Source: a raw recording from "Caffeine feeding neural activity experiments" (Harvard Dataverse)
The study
Five starved, tethered female Drosophila were imaged in 4-min trials before, during and after drinking sucrose alone (one fly), or sucrose with 8 mg/ml (one) or 40 mg/ml caffeine (three). Controls are the pre-feeding trials and the sucrose-only fly; trials of one fly are repeated measures.

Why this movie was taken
It is one whole post-feeding trial of high-caffeine fly 2, on an air-supported ball, starting 14.4 min after the start of its feeding trial (40 mg/ml caffeine + 8 mg/ml sucrose). It was not chosen for its content and may be uneventful. Top left: two-photon cross-section of the cervical connective, dorsal up (inferred), 0.48 µm/px across; axons appear as ellipses, with the paired giant fibres at the dorsal midline. Green is pan-neuronal GCaMP6f (calcium), magenta tdTomato (anatomy); not motion-corrected. Top right: motion-corrected GCaMP dF/F (black 0 or less, blue 40%, red 100%, orange 200%, yellow 300%, white 400% or more), relative to this trial's dim frames; residual motion can mimic signal. Bottom: synchronised side camera, head right, scale unknown. 243 frames, 0.986 s each, time-averaged, so moving legs or ball blur and steps are unresolved.

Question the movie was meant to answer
Does calcium activity in the connective change during this post-feeding trial, where and when, and how does it relate to the fly's visible behaviour?

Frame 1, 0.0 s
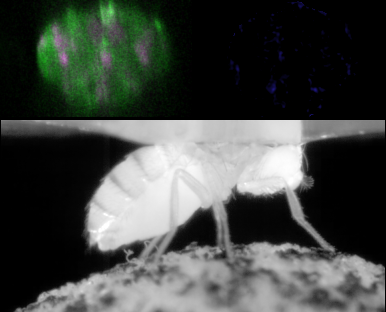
The cervical connective is the fly's neck cord, cut across here so that its axons appear end-on. Descending axons carry brain commands to the motor circuits of the ventral nerve cord, while ascending axons report limb movement and body state back to the brain. Spikes let calcium into these axons and brighten GCaMP6f, whereas tdTomato should not follow calcium. The paired larger profiles flanking the dorsal midline are probably the giant fibres, which drive escape.

The trial asks whether this traffic changes after a high caffeine dose. Caffeine's known targets include adenosine receptors, phosphodiesterases and ryanodine receptors. In flies its wake-promoting action does not need the one known adenosine receptor but does need dopamine signalling (PMC4751479), so any effect here could come through dopamine and cAMP or through calcium stores.

At present the connective is near its baseline: dF/F shows only scattered, weak specks, some along the edge where residual motion is likely. The strong raw GCaMP at the dorsal midline and lateral margin therefore probably reflects baseline fluorescence or expression rather than a burst of firing. The fly stands with its visible legs planted and sharply outlined, so it moved little during this second. Its abdomen is swollen and pale, consistent with a recent meal, although eggs could contribute and one frame cannot show that caffeine is acting.

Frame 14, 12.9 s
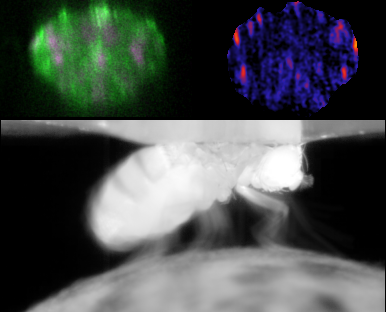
The fly switches from rest to vigorous movement, and much of its connective becomes active with it. It stays planted until about 8 s; at 8.9 s the abdomen and legs begin to blur while dF/F is still low. By 10.9 s the legs and ball are smeared, which suits walking, though streaks ahead of the head suggest foreleg reaching or flailing too. At 11.9 s the abdomen bends down towards the ball for about a second, then lifts again.

A ventrolateral pair of spots appears first, at about 60–80% by 9.9 s. At 12.9 s, just as the abdomen lifts, calcium peaks in roughly mirror-image lateral spots: the ventrolateral pair near 100% and dorsolateral rim spots at about 130–180%. This symmetry suggests paired tracts recruited on both sides, probably a mix of descending drive and ascending feedback. In other recordings, ascending axons report behavioural states such as walking better than the movements of single legs (PMC10076225). The inner ventrolateral pair is the more credible signal; the outermost spots lie on the rim, and the connective has shifted sideways, so residual motion may inflate them.

One-second averaging cannot show whether calcium led or followed movement. Ordinary locomotor arousal could explain this bout without caffeine.

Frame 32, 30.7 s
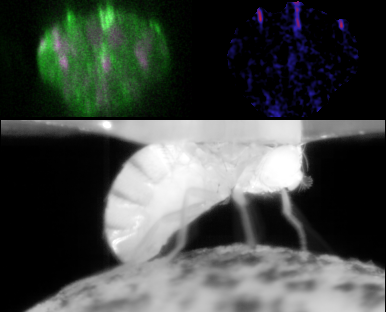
The fly moves from vigorous leg movement to foreleg sweeping, rest and then abdominal bending, and its active axons change with each. Whole-leg bouts blur the ball at 13.9–15.8 and 18.8–19.8 s; between them, at 16.8–17.8 s, it braces on a nearly still ball and sweeps its forelegs. Calcium stays raised throughout, with the dorsal midline reaching about 110–140%. This site need not mean giant-fibre firing: no escape is visible, and tdTomato there rises with GCaMP, so motion at the dorsal edge contributes.

By 21.8 s the ball is still again, the middle and hind legs are planted and the forelegs sweep. Ventral spots near the midline reach about 100% while tdTomato barely changes, so calcium rises there without walking, possibly in foreleg command or feedback axons. Once the legs settle, by 24.7 s, dF/F falls almost to baseline, which argues against a sustained caffeine-driven rise.

At 28.7 s the legs and ball blur again and the abdomen curls onto the ball, yet dF/F is still near baseline, so movement alone is not enough. From 29.7 s two dorsal flanking spots rise to about 70–90%, and the dorsal midline weakly, while most of the connective stays quiet. The flanking spots may be axons linked to abdominal or hind-leg action.

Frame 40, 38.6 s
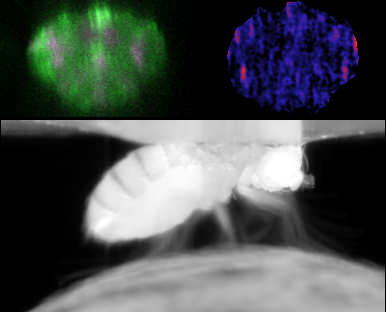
The fly keeps moving its legs with its abdomen bent, then straightens the abdomen, and the active axons switch with posture more than with leg movement. From 31.7 to 35.6 s its legs step or push and the ball turns, most clearly at 33.6 s, with the abdomen held down against the ball. The dorsal flanking pair peaks at about 130–140% at 33.6 s, where GCaMP doubles but tdTomato rises by under a third, so much of this is probably calcium: commands or feedback for abdominal bending, or for pushing.

At 36.6 s, as the abdomen begins to lift, the flanking pair fades and the ventrolateral pair starts to rise. By 37.6 s the abdomen is clear of the ball and that pair reaches about 70–100%, and dorsolateral rim spots join it, amid a weak connective-wide rise and vigorous leg movement. This weakens my earlier link between the lateral spots and leg movement alone: they were largely absent at 33.6 s despite a moving ball. They may depend on gait, vigour, posture or the change of posture itself.

The connective also shifts with posture, so a changed imaging plane could contribute; the ventral-edge glow at 33.6 s is probably cropping or motion. Nothing here singles out caffeine.

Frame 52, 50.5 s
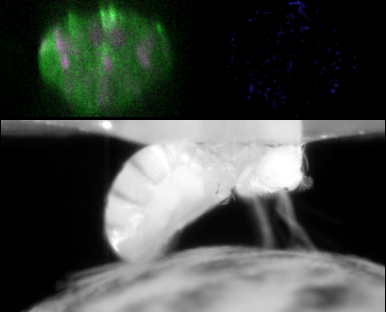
The fly shifts from vigorous whole-leg movement to repeated foreleg sweeping, while connective activity becomes sparser. At 40.6 and 42.6 s its ball is nearly still and its middle and hind legs mostly support it, but at 41.6 s between them a whole-leg bout smears the ball. The lateral spots fade on either side of this bout while the dorsal midline stays near 80–110%. Because the abdomen is lifted, this midline activity is not specific to abdominal bending. It halves by 43.5 s although sweeping continues to 46.5 s, so it may belong to the leg bout, to arousal or to decaying calcium. tdTomato at the same dorsal edge also rises, so part of it is motion. A brief ventral spot near the midline at 44.5 s, without a matching tdTomato change, weakly supports my earlier foreleg link, but it is not clear at 46.5 s.

The legs settle at 48.5 s and dF/F drops. The abdomen starts down at 49.5 s and is curled onto the ball at 50.5 s, with ball and leg blur, yet the connective is almost at baseline. The dorsal flanking axons therefore do not fire simply because the abdomen bends; they may follow pushing effort or respond later, or the connective's shift may hide them. The repeated returns to baseline argue against sustained connective-wide calcium elevation.

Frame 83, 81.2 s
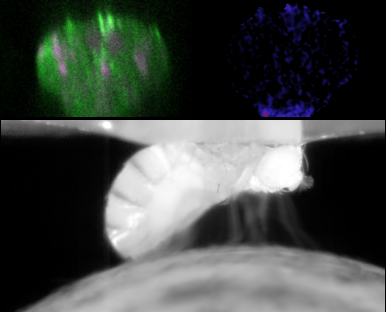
The fly alternates between abdominal curls, whole-body movement, foreleg sweeping and short pauses, and different axons follow different parts of this sequence. While the abdomen stays on the ball, the dorsal flanking pair rises at 51.5 s and reaches about 70–100% by 53.4 s, with little tdTomato change, then fades as the abdomen lifts at 54.4 s. It therefore joins the curl late rather than failing to appear.

Lifting brings the ventrolateral pair to about 50%. A whole-body jerk at 64.3 s raises it to about 70–90%, and vigorous movement at 76.2 s raises both it and the dorsal flanking pair to about 70–80%, with a weak rise elsewhere. That fits widespread motor drive and sensory feedback.

Foreleg sweeping on braced legs is less consistent. dF/F is low at 60.4 s, whereas at 66.3–68.3 s the dorsolateral rim reaches about 70% and a weak ventral spot near the midline returns, so the foreleg link remains possible but unreliable. During the pauses at 62.3 and 72.3 s the connective is nearly silent.

From 77.2 s the abdomen is curled again with legs moving, and by 81.2 s only weak dorsal signal remains. The ventral-edge glow is probably motion or cropping. Activity still tracks brief bouts, with no sustained caffeine-like rise.

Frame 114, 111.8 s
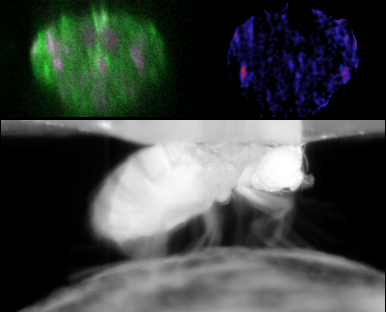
The fly cycles between a curled and a lifted abdomen, and its lateral axons fire most as the abdomen lifts. At 86.1, 97.0 and 106.9 s the abdomen is curled onto the ball while legs and ball blur, yet most of the connective is near baseline, so vigorous movement alone does not predict activity.

The clearest burst follows the lift at 87.1–89.1 s. The ventrolateral pair reaches about 70–100%, and the dorsolateral rim spots 110–160%, then 150–190% at 91.0 s, when the ball is still and the forelegs sweep. By 93.0 s both have faded although the abdomen is still lifted and the fly stands, so this is a transient, not a response to held posture. A smaller burst with an uneven ventrolateral pair accompanies the lift at 101.9–102.9 s, and another begins at 111.8 s, at about 60–90%, as the abdomen moves. These axons may carry commands or feedback for straightening the body and starting a leg bout.

The dorsal flanking pair does the reverse. It reaches about 70–100% at 100.0 s and 70–80% at 109.9 s, both within curls, with almost no tdTomato change. It may follow hind-leg or pushing effort there. The connective shifts with each posture, so motion could inflate the rim spots. Repeated returns to baseline still show no sustained caffeine-like rise.

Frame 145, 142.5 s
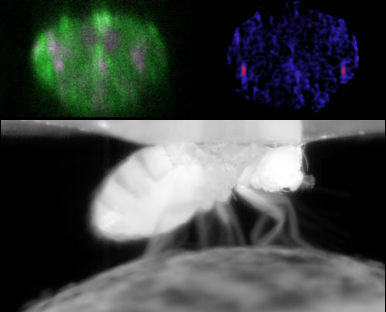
The fly keeps alternating between a curled and a lifted abdomen, and its lateral axons are active mainly in the lifted state. At 116.8 and 132.6 s the abdomen presses on a moving ball, yet dF/F is near baseline. The dorsal flanking pair is absent at 116.8 s but appears two seconds later in the same curl, at about 90% at 118.8 s, and only weakly near 132 s. It is thus a brief event within some curls, not a steady correlate of bending.

The strongest lateral burst runs from 120.7 to 126.7 s. As the abdomen lifts and the legs move, the ventrolateral pair reaches about 80–110% and the dorsolateral rim climbs to about 160–220% by 125.7 s. At 126.7 s the ball is nearly still and the hind legs brace while both groups remain high, but by 127.7 s they have mostly faded with the abdomen still lifted. They therefore seem to follow a bout and its aftermath rather than posture itself.

From 135.6 to 139.6 s the forelegs sweep on a braced body. The rim reaches about 70–110%, the ventrolateral pair is weak and uneven, and at 139.6 s a ventral spot near the midline reaches about 70%. At 142.5 s leg movement resumes: the ventrolateral pair returns to about 80–90% while the rim stays near 50%, so the two probably have different sources. Curling could still shift the imaging plane. No sustained rise points to caffeine.

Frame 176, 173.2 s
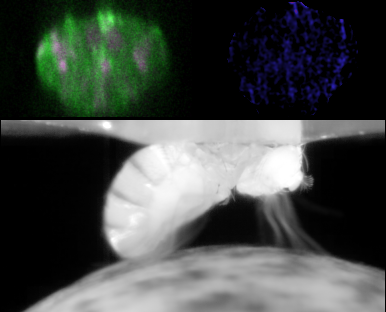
The fly again switches between a lifted abdomen with active lateral axons and a curled abdomen with a mostly quiet connective. It first stands still at 151.4 s, abdomen up, and dF/F is already low; the abdomen then descends at 152.4 s. So stillness, not contact with the ball, accounts for that drop.

The curl is not wholly silent. At 154.4–155.4 s the dorsal flanking pair reaches about 80–110%, with the dorsal midline near 70%, while tdTomato at the flanking sites is unchanged. They fade by 157.4 s although the abdomen stays down. With the abdomen on the ball at 158.3 and 173.2 s, dF/F is near baseline although the legs still blur.

The lateral burst begins with the lift at 161.4 s, when the ventrolateral pair peaks at about 100–120%. The dorsolateral rim spots follow, reaching about 140–210% at 162.4–163.3 s as the forelegs sweep on a nearly still ball. Both weaken through 168.2 s while ball and legs move. Foreleg sweeping at 146.5 s also brings the rim to about 130% and a ventral spot near the midline to about 90%, the latter without a matching tdTomato rise, which keeps a foreleg link possible.

The connective shifts with posture, so motion or a changed plane could still contribute, mostly at the rim. Activity remains episodic, with nothing specific to caffeine.

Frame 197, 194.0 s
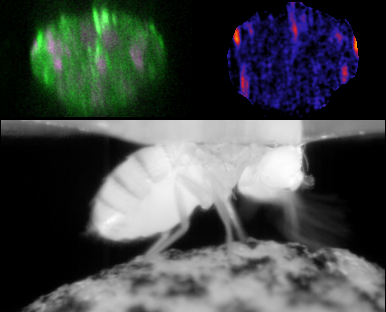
The fly again goes quiet in its connective when curled and active when it uncurls, and it now extends its proboscis during a curl. From 173.2 to 180.1 s the abdomen stays on a moving ball while legs blur, including streaks ahead of the head, yet dF/F falls almost to nothing. So foreleg motion is not enough to recruit the lateral axons.

As the abdomen lifts, the ventrolateral pair rises to about 70% at 182.1 s and the dorsolateral rim to 80–170% at 183.1 s. By 184.1 s, with the ball nearly still and the forelegs sweeping, both are already fading.

The fly then curls again, and from about 188 to 191 s its proboscis projects beneath the head, nearly to the ball at 189.0 s. This could be feeding-like probing, regurgitation or discomfort; the camera cannot tell. The lateral axons stay quiet. One dorsal flanking spot reaches about 80% at 190.0 s; the section's shift dims tdTomato at both sites, so the one-sidedness is uncertain. It could relate to curling, hind-leg effort or proboscis movement.

Uncurling at 192.0 s brings a second, stronger burst. By 194.0 s the rim reaches about 150–180%, and the ventrolateral pair and dorsal midline about 80–100%, while the forelegs sweep on a still ball. Nothing suggests sustained caffeine action.

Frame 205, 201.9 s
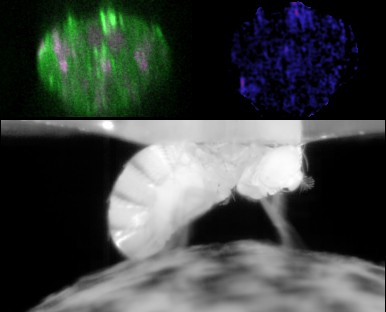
The fly passes from foreleg sweeping through whole-leg movement to another abdominal curl, and its lateral axons begin to quieten before the curl is visible. They stay active from 194.0 to 197.9 s, first on a nearly still ball, then as the ball and all legs blur. The dorsolateral spots peak at about 170–220% at 195.0 s and have declined to about 120–160% by 197.9 s, so sweeping on a braced body is not required, and the signal wanes while movement continues. The dorsal midline drops sooner, from near 100% to about 50% by 195.0 s, so it probably has a different source.

At 198.9 s the ball is still again and the forelegs sweep with the abdomen lifted, yet both lateral groups have weakened further. Curling alone therefore cannot explain the drop; drive or feedback is probably running down some seconds after the body straightened, although rim motion remains possible.

By 200.9 s the abdomen presses on a moving ball and dF/F is low, with only weak dorsal midline signal. One ventrolateral spot persists at about 60% to 201.9 s, so the quiet of the curled state is not absolute. Nothing here singles out caffeine.

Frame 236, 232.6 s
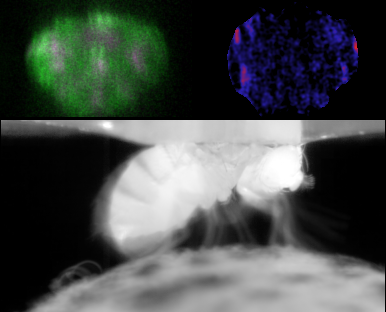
The fly repeats its two-state cycle to nearly the end of the trial, now with repeated proboscis extension during the curls. The proboscis projects beneath the head at about 205–207 s and again from 224.7 s to about 228.6 s, each time with the abdomen curled onto the ball and the legs blurring. Feeding-like probing, regurgitation or an effect of the dose are all possible. Most of the connective stays near baseline then, as it does in the curl without visible extension at 222.7 s.

One dorsal flanking spot reaches about 60% at 206.8 and 226.6–227.6 s but not at 222.7 s, so it coincides with the proboscis episodes as well as with the curl. Some ascending axons do report proboscis extension (PMC10076225), but hind-leg effort is equally possible: streaks behind the abdomen at 206.8 s suggest kicking or grooming. The other flanking site is dim in tdTomato as well, so one-sidedness may reflect the section's position.

The lateral axons rise with each uncurling. From 208.8 to 213 s the dorsolateral rim reaches about 90–140% and the ventrolateral pair 40–70%. A weaker burst follows from 217.7 s, at about 90% and 50–60%. At 232.6 s the abdomen moves within the exposure and both groups reappear; the connective smears too, so some of this may be motion. Without a sustained rise, the cycle cannot be attributed to caffeine.

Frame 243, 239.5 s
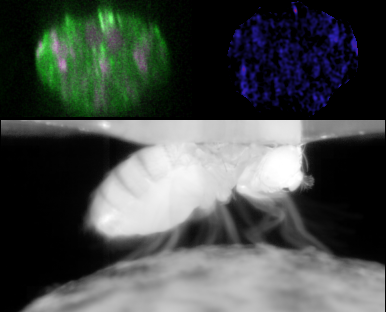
The fly lifts its abdomen and keeps it lifted to near the trial's end, but its lateral axons quieten anyway. As the abdomen rises at 233.6 s with legs and ball moving, both lateral groups brighten together: the ventrolateral pair to about 120–130%, the dorsolateral rim spots to about 160–180%. The ventrolateral pair then weakens within a second. The rim spots stay at about 170–230% at 234.6–235.5 s, while the forelegs sweep over a braced body and nearly still ball, then fade.

By 239.5 s dF/F is near baseline although legs and ball blur again. So these axons do not simply follow the lifted state. As in most earlier lifts, they respond most to the uncurling and the start of the bout, ventrolateral first and dorsolateral about a second later, with drive or feedback then declining over a few seconds. The fade seems too slow for GCaMP6f decay alone. tdTomato at the ventrolateral pair and one rim spot rises much less than GCaMP during such lifts, so most of that signal is probably calcium; at the other rim spot motion contributes more.

The trial shows brief, behaviour-linked activity without a sustained rise; attributing any of it to caffeine requires the pre-feeding and sucrose-only trials.

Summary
The cervical connective carries descending commands from brain to ventral nerve cord and ascending reports of movement and body state. Spiking raises axonal calcium, which GCaMP6f reports.

The fly first stands still with a quiet connective (0 to about 8 s). Movement then begins, and calcium rises broadly and in lateral and dorsal midline sites (9.9–19.8 s). When the legs settle, it falls almost to baseline (24.7 s). From 28.7 s the fly cycles between curling its abdomen onto the ball and lifting it, with whole-leg movement or foreleg sweeping on braced legs. In later curls it also extends its proboscis (about 188–191, 205–207 and 225–229 s).

Lateral axons are mostly quiet during curls despite leg blur (86.1, 132.6, 173.2–180.1 s). They fire in bursts as the abdomen lifts (37.6, 87–91, 120.7–126.7, 161–163, 192–197, 233.6–235.5 s): a ventrolateral pair peaks with the lift, dorsolateral rim sites about a second later, and both fade over several seconds even if the abdomen stays up. A dorsal flanking pair does the opposite, rising briefly within many curls (33.6, 53.4, 100.0, 118.8, 155.4 s). Activity therefore depends on transitions and behavioural state, not movement or posture alone.

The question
Partly answered. Calcium changes repeatedly, but in brief bouts. It is low at 0.0 s, high laterally at 12.9 s, dorsal flanking at 33.6 s, ventrolateral with weaker rim signal at 38.6 s, strongest at the dorsolateral rim at 125.7, 195.0 and 235.5 s (to about 220%), and near baseline at 239.5 s. In lifts, tdTomato rises only about 10–20% at the ventrolateral pair and one rim site, where GCaMP rises about 40–90%, so these are mostly calcium; the other rim site (tdTomato up about 55%) and the dorsal midline carry more motion. The weak connective-wide rise is partly shared by tdTomato and is the least secure signal.

One-second averaging hides whether calcium leads or follows movement. Raw fluorescence shows no clear trend from start to end, but an elevation lasting the whole trial would be missed. A later sucrose-only trial (31 min) also shows brief lateral and dorsal bouts, with strong dF/F covering a larger share of the section, so bouts of this kind do not need caffeine. That fly's abdomen stayed lifted in the frames sampled, whereas the two other high-dose flies also curled at 14 min. With one control fly at a different time, a caffeine effect on curling is only a suggestion, and the pre-feeding trials are still needed.

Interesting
1. The abdomen curls repeatedly while most of the connective stays quiet, later with the proboscis out. Flies bend the abdomen for egg laying, but also to defaecate, groom or sample the substrate (PMC10356611); the purpose here is unknown, and no egg is seen. The cycle is clear, its meaning and any drug link are guesses. Test by scoring curls and proboscis extensions before and after sucrose or caffeine in more flies.

2. Lateral and dorsal flanking axons alternate: the first mark uncurling, the second a moment within the curl. The pattern is fairly clear, because tdTomato changes little at most of these sites. Test with sparse descending- or ascending-specific GCaMP lines, then silence each group.

3. Lateral signals fade while movement continues (197.9, 239.5 s), and similar foreleg sweeping accompanies low activity at 60.4 s but strong activity at 194.0 s. Time since the last uncurling may explain much of this, suggesting axons that encode bout onset, effort or arousal. The cause is uncertain. Test with faster imaging aligned to tracked movement onsets.

